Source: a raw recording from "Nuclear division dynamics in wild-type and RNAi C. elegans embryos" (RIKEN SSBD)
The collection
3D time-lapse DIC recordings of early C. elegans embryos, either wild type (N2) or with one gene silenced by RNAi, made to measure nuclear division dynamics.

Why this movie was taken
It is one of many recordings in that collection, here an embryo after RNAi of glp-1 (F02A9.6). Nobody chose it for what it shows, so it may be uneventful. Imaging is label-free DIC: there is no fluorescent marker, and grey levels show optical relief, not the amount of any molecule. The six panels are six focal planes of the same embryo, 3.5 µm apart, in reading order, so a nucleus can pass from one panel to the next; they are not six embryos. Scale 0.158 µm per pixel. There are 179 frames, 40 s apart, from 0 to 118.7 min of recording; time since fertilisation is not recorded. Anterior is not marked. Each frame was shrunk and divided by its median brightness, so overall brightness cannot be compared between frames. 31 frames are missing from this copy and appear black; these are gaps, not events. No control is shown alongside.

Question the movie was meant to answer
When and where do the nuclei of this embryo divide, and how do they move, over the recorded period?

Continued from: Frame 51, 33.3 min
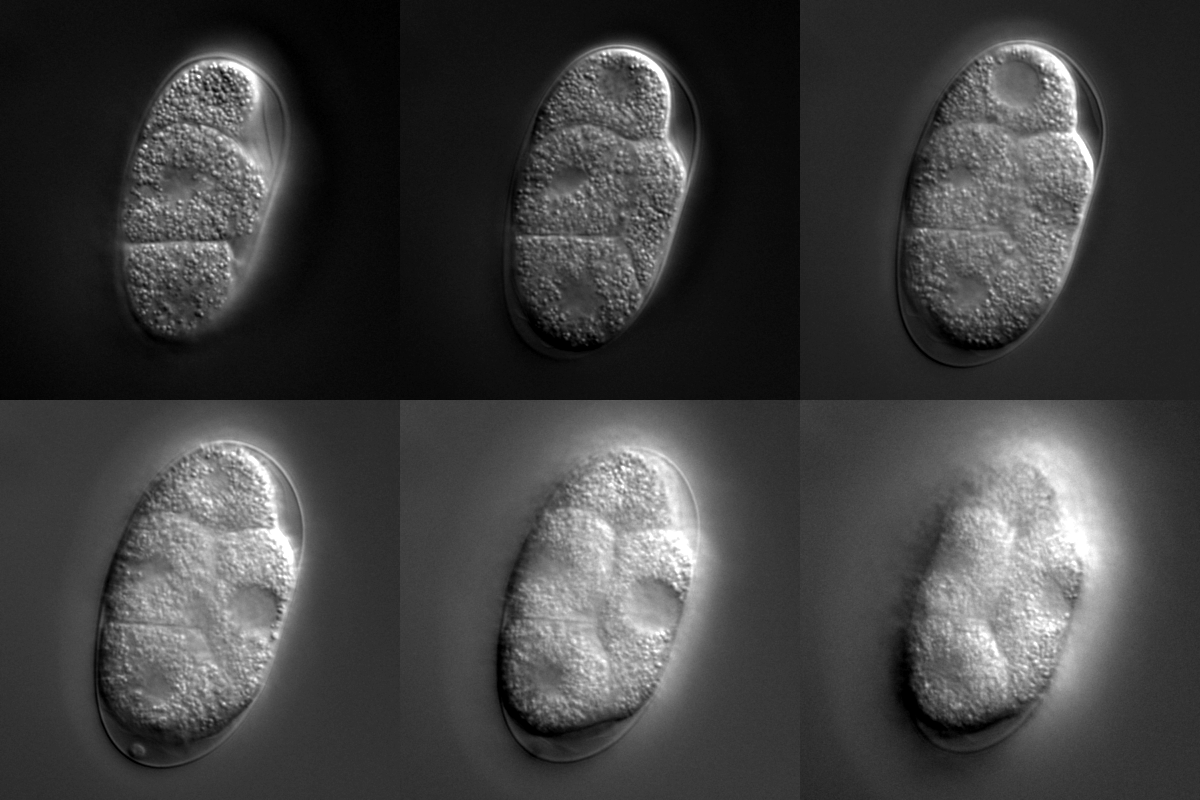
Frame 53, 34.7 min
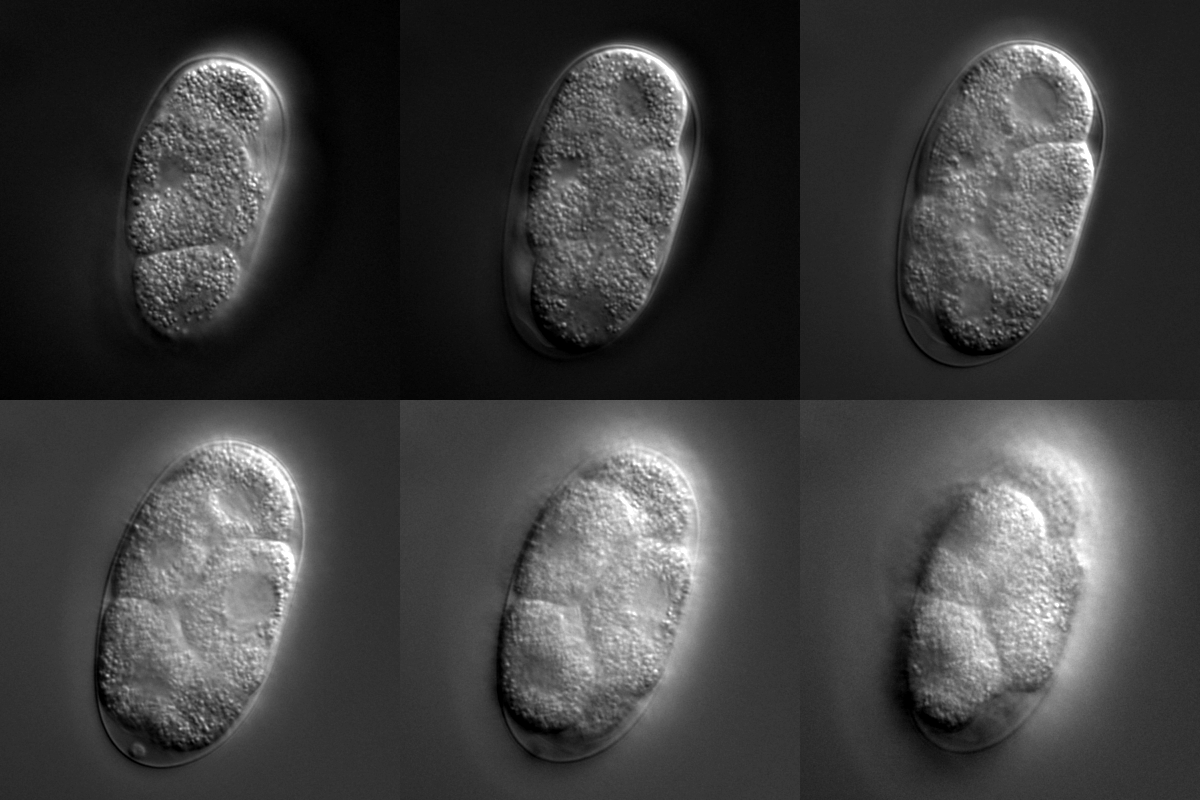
ABa and ABp are now dividing left–right, and their daughters are skewing along the body axis. In the first plane, the ABa–ABp boundary tilts and shifts toward the anterior. In the deeper planes it shifts posteriorly, and ABp's deep daughter enlarges over P2. P2 is crowded toward the ventral side and fills much of the gap there.

The boundary blurs in the second and third planes, as expected if it now slants steeply through depth. The dorsal surface there has also drawn away from the eggshell, probably as the cleavage rings constrict. Closure of the furrows, which lie nearly parallel to these planes, cannot be confirmed.

In wild type, chiral actomyosin flows help place left AB daughters anterior to right ones. The skew fits that handedness if the first plane is the embryo's left.

EMS and P2 still have round nuclei, but EMS's is less crisp, perhaps nearing mitosis or shifting in depth. This skew appears before GLP-1's later inductions and gives no clear sign of knockdown.

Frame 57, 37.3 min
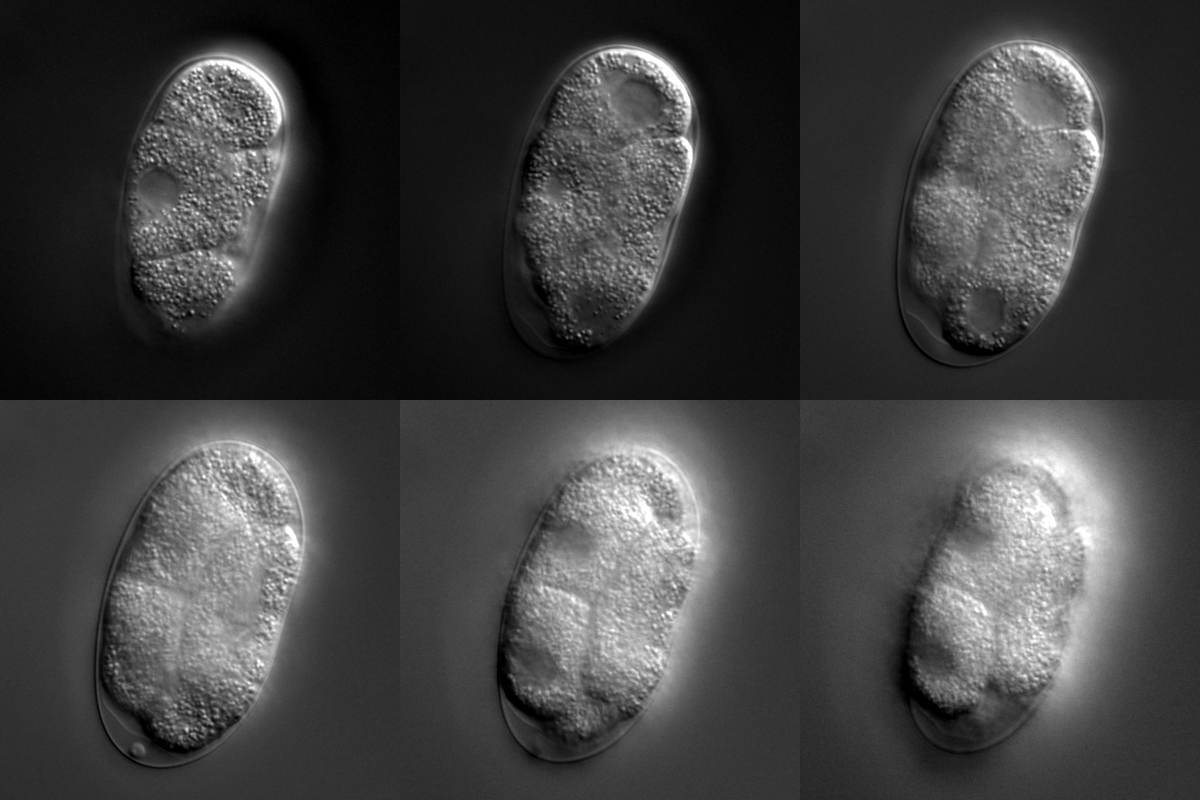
The embryo has reached the six-cell stage, and EMS is entering mitosis. ABa and ABp have probably finished cytokinesis, because each now has a left and a right daughter, here assigned by assuming the first plane is the left side. ABar has become a separately outlined cell in the deep planes, while ABal lies farther anterior in the shallower ones.

Nuclei return over about two minutes. ABpl's becomes a crisp disc in the first plane, and ABal's is now distinct at the anterior end. ABpr's clear area appears deep by 36.0 min, and ABar's is plain only at 37.3 min. The left–right skew persists after division.

EMS's nuclear disc faded by 36.0 min without reappearing in neighbouring planes, favouring envelope breakdown over a depth shift. A faint clear zone along the ventral side may be its spindle, which P2's Wnt signal normally orients along the body axis. P2's nucleus remains sharp, fitting its normally later division. Nothing here shows a glp-1 effect.

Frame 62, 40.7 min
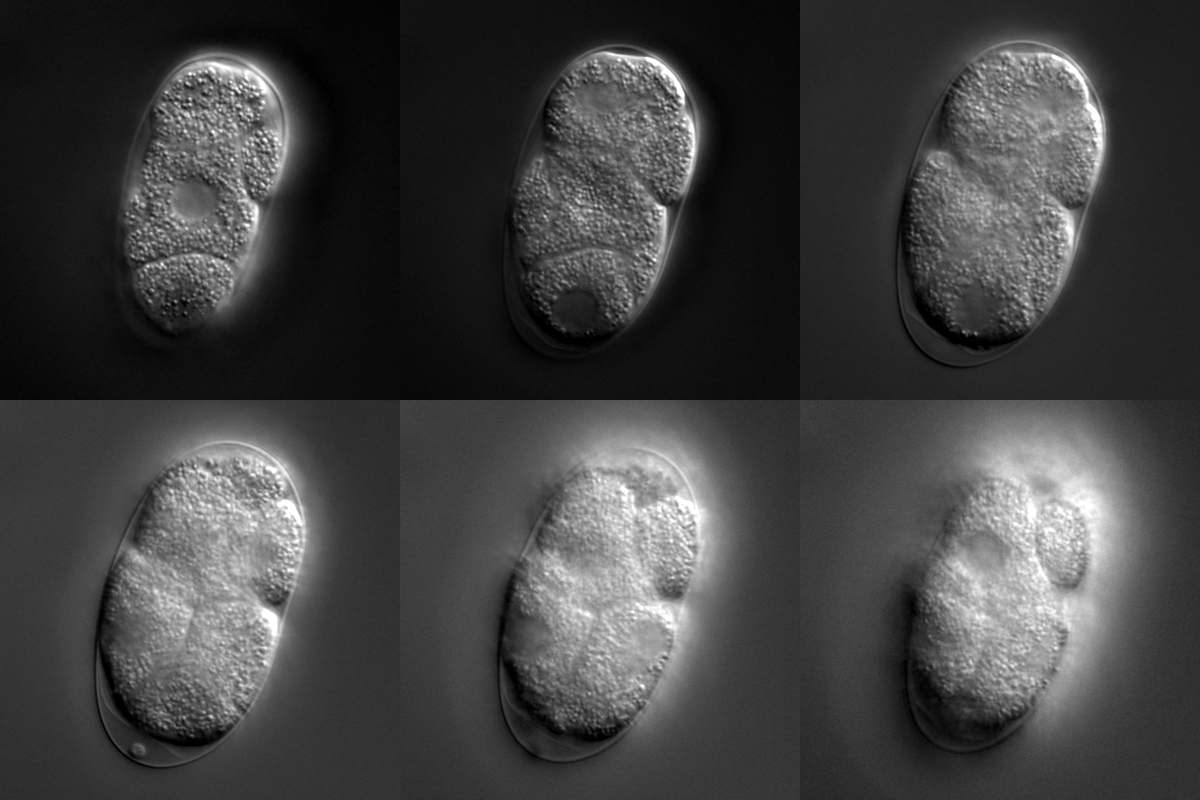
EMS has divided along the body axis, taking the embryo to seven cells, and P2 has now entered mitosis. By 38.0 min a ventral notch marked EMS's actomyosin furrow, which deepened by 38.7. The rounded cell behind this cleft, beside P2, is presumptive E; presumptive MS lies in front of it, with a clear nucleus in the deep planes by 40.7 min. This supports the earlier reading of EMS's mitosis and body-axis spindle, and fits Wnt and SRC-1 signalling from P2 that does not depend on GLP-1.

P2's nucleus was still a round space at 38.7 min, but by 40.7 it is only a diffuse, elongated clear zone, consistent with envelope breakdown and spindle assembly during the gap between. P2 thus follows EMS by roughly three to four minutes, as its slower germline clock normally requires.

ABal keeps a sharp nucleus at the anterior end. ABpl's nucleus moved from the dorsal margin toward the middle of its cell, probably as the cell spread ventrally while EMS's daughters rearranged.

MS lies against the ABa daughters, whose descendants it normally induces through GLP-1. That later step is where knockdown could matter; normal-looking EMS division does not test it.

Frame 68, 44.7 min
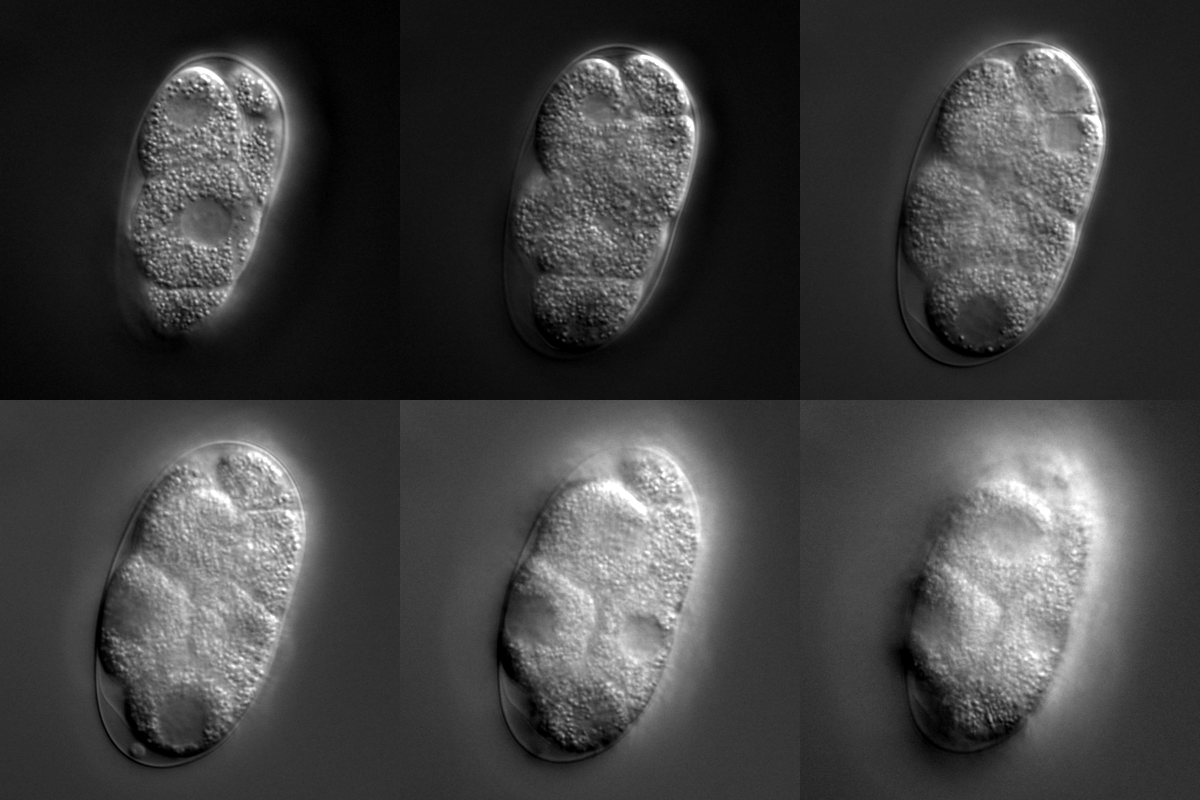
P2 has divided into presumptive C and P3, taking the embryo to eight cells. At 40.7 min it had only a diffuse clear zone, suggesting mitosis; by 41.3 min a notch cut its posterior surface. C is now the larger dorsal daughter and P3 the smaller one beside E, as expected when PAR polarity offsets P2's spindle. By 44.7 min both have clear nuclei.

E and P3 now meet along a flat boundary, their two nuclei side by side near the ventral surface, with MS's nucleus anterior to them in deeper planes. The curved ABal–ABpl interface has straightened, probably as adhesion and cortical tension rebalance. ABpr's nucleus has enlarged and moved slightly posteriorly. A dorsal notch persists between ABpl and C in the outer planes.

The four AB nuclei remain unbroken, so their next mitosis has not begun. P2's timing and asymmetry look normal; MS-to-AB signalling through GLP-1 normally comes later, among the next AB descendants.

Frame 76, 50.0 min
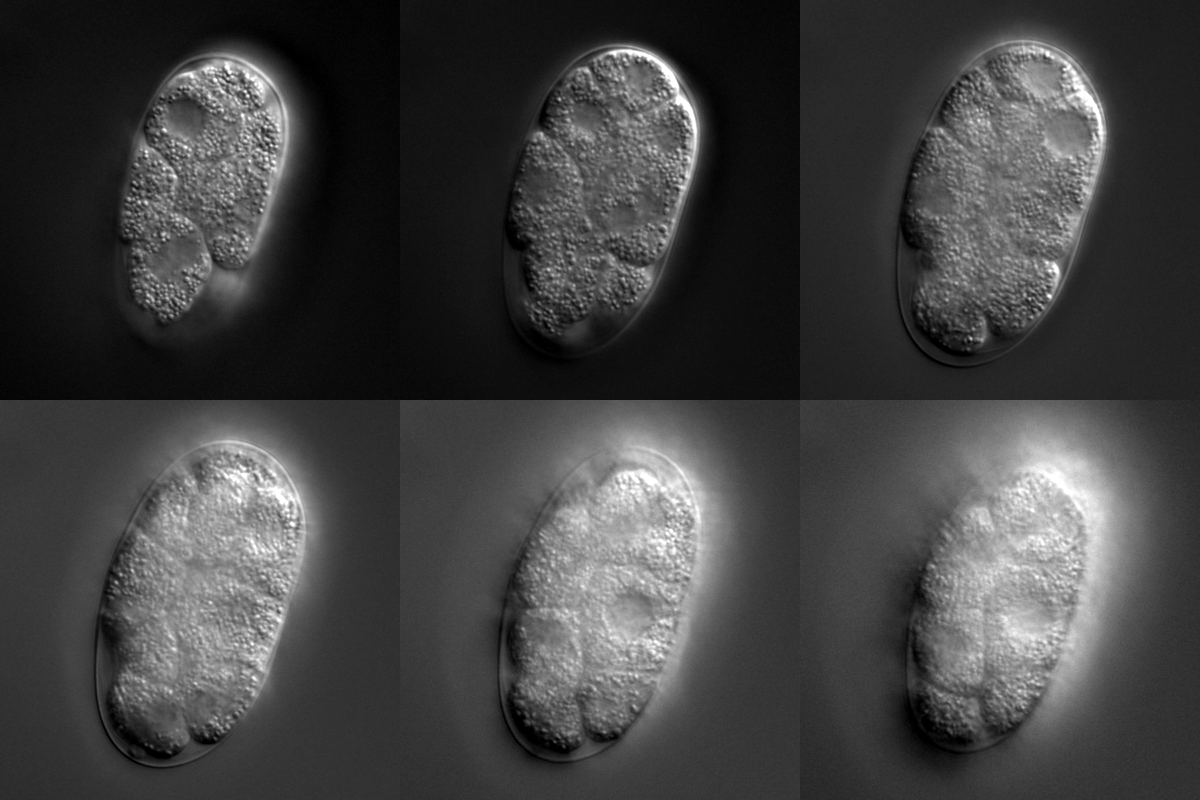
The embryo has gone from eight to a probable 12 cells as its four AB granddaughters divided nearly together. Their nuclei were intact at 45.3 min; by 46.7 min ABpl's had become a broad oblique clear zone and ABal's had lost its crisp outline. At 48.0 min ABpl held a narrow clear bar, probably its spindle, while the other AB nuclei were indistinct.

By 50.0 min ABpl has split along that tilt, one daughter already re-forming its nucleus anteriorly. A cleft at the anterior end probably separates ABal's daughters. New dorsal and deep boundaries suggest that ABar and ABpr have also divided, though their daughters are hard to assign.

MS, E, C and P3 keep round nuclei, as expected of their slower cycles. MS now borders several new AB cells. In wild type, its signal acts through GLP-1 on ABalp and ABara at this stage, so knockdown could now alter pharyngeal fates, but contact alone cannot reveal signalling.

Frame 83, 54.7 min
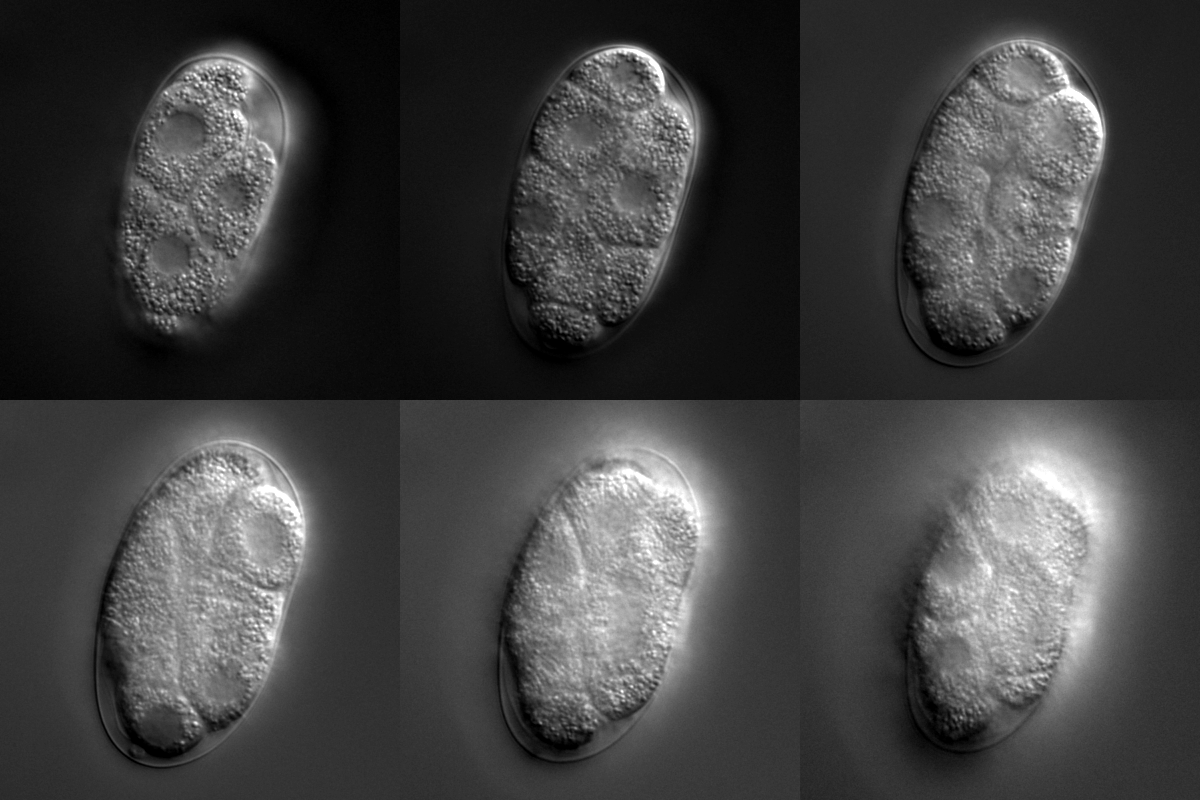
The embryo holds at about 12 cells: the new AB cells return to interphase while MS, the large mid-ventral cell, enters mitosis. Its nucleus, in front of the old EMS cleft in the deep planes, was sharp until 51.3 min, blurred at 52.0, and was gone from every plane by 53.3, favouring envelope breakdown. By 54.7 min a clear zone stretches along the body axis there, probably its spindle; no furrow is resolved.

E, farther posterior, keeps a round nucleus that only begins to lose crispness at 54.7 min. MS preceding E is the normal order. C's and P3's nuclei remain intact, fitting their slower cycles.

AB nuclei round up into crisp discs, and one, probably an ABpl daughter, rises into the outermost plane by 54.7 min as cells repack. A gap opens at the posterior-ventral shoulder beside P3. In the deepest plane, a granule-poor bridge between two dorsal cells gave way to a sharp crosswise boundary by 50.7 min. Their positions fit one daughter of ABar and one of ABpr better than sisters, but their parentage is not certain.

Any loss of MS-to-AB signalling through GLP-1 remains invisible.

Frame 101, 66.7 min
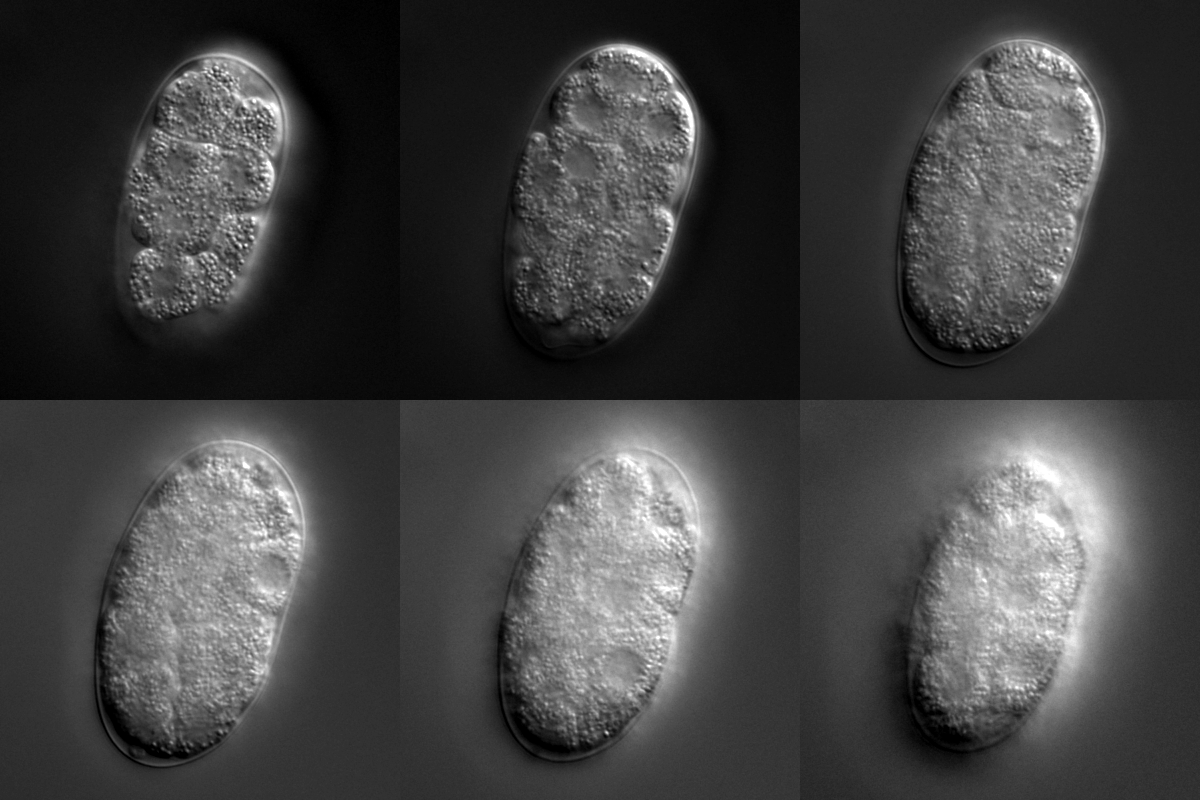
The embryo runs through its founder-cell divisions one by one, MS, E, then C, and then begins another nearly synchronous AB wave. At 56.7 min a deep ventral cleft parts MS's anterior daughter from the rounded cells behind it, and it relaxes by about 59 min as nuclei re-form on both sides. E's nucleus softens from 55.4 min and is gone by 56.7; two small nuclei replace it along the body axis by 58.7–59.4 min.

C's large nucleus on the left blurs at 59.4 min. By 60.7–61.4 its body-axis division leaves a flat boundary across the left surface, with one daughter nucleus on each side by 62.0. The posterior daughter spreads into the posterior-ventral gap, probably as adhesion broadens its contacts. The order and spacing look normal.

The AB cells repack in interphase until about 64.7 min. By 66.7 min most of their nuclei are replaced by diffuse zones or tiny new ones, and notches divide the left anterior surface, indicating anaphase and cytokinesis. Some 18–20 minutes separate this wave from the last, a normal lengthening. P3's nucleus also blurs at 66.7 min, whereas the MS, E and C daughters keep theirs. Such order argues against a broad cell-cycle defect but leaves GLP-1-dependent fates untested.

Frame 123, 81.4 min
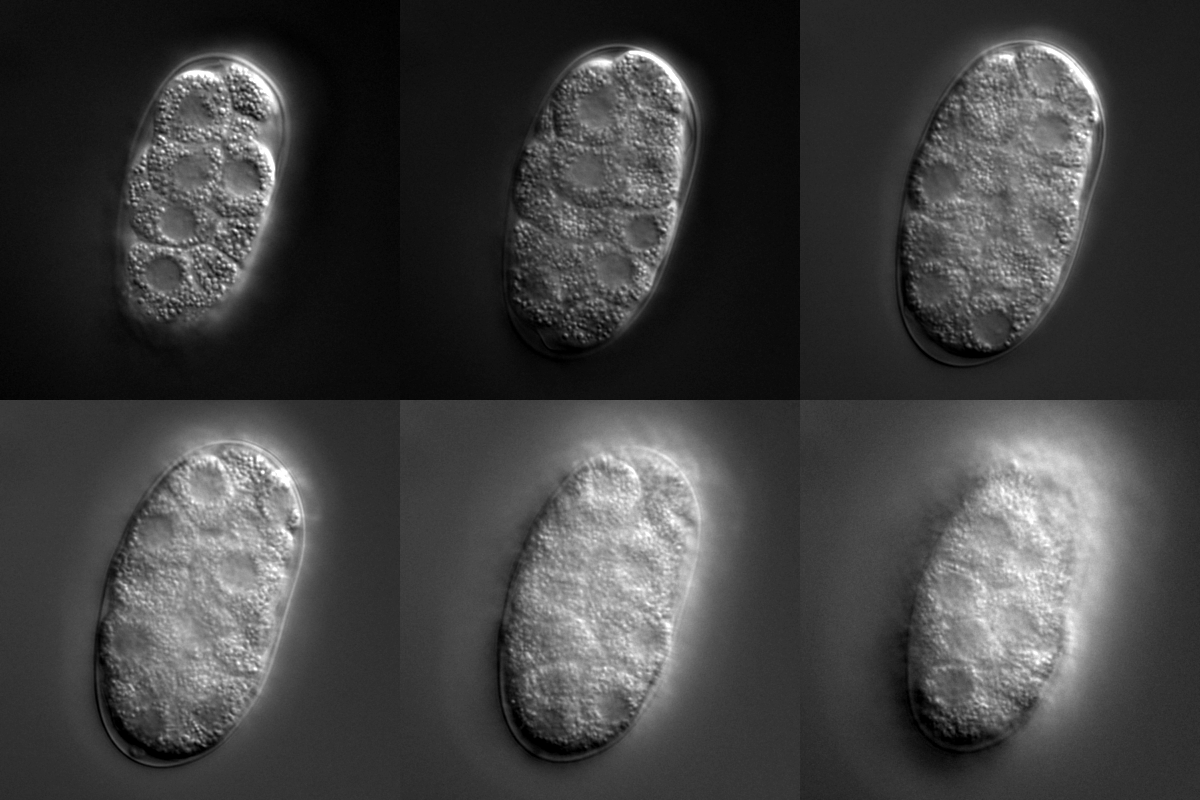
The embryo has completed the AB division wave, P3 and MS's daughters have divided, and an E daughter is beginning to move inward. Compact AB nuclei are back by 68.0 min and swell into crisp, yolk-free discs that persist to 81.4, probably reflecting nuclear import and S phase. No new AB mitosis has begun.

P3's nucleus is lost by 68.0 min as a small rounded cell appears at the posterior-ventral end, presumably its division into D and P4. In the deep planes, MS's daughters keep broad nuclei until about 73 min, lose them by 75–76, and are replaced at 76.7 by bulging cells around a sharp V-shaped boundary. Nuclei return and the bulges flatten by 81.4. Sixteen AB cells, four MS granddaughters and two each from E, C and P3 would make 26.

E's two daughters do not divide, and their large nuclei stay sharp. From about 78 min the anterior one shifts 2–3 µm away from the ventral surface. In wild type, the E daughters are the first cells to ingress, at the 26-cell stage (PMC4152275), by apical actomyosin constriction (PMC10081768), so gastrulation is probably starting. Basic proliferation continues, as expected if glp-1 loss changes fates instead.

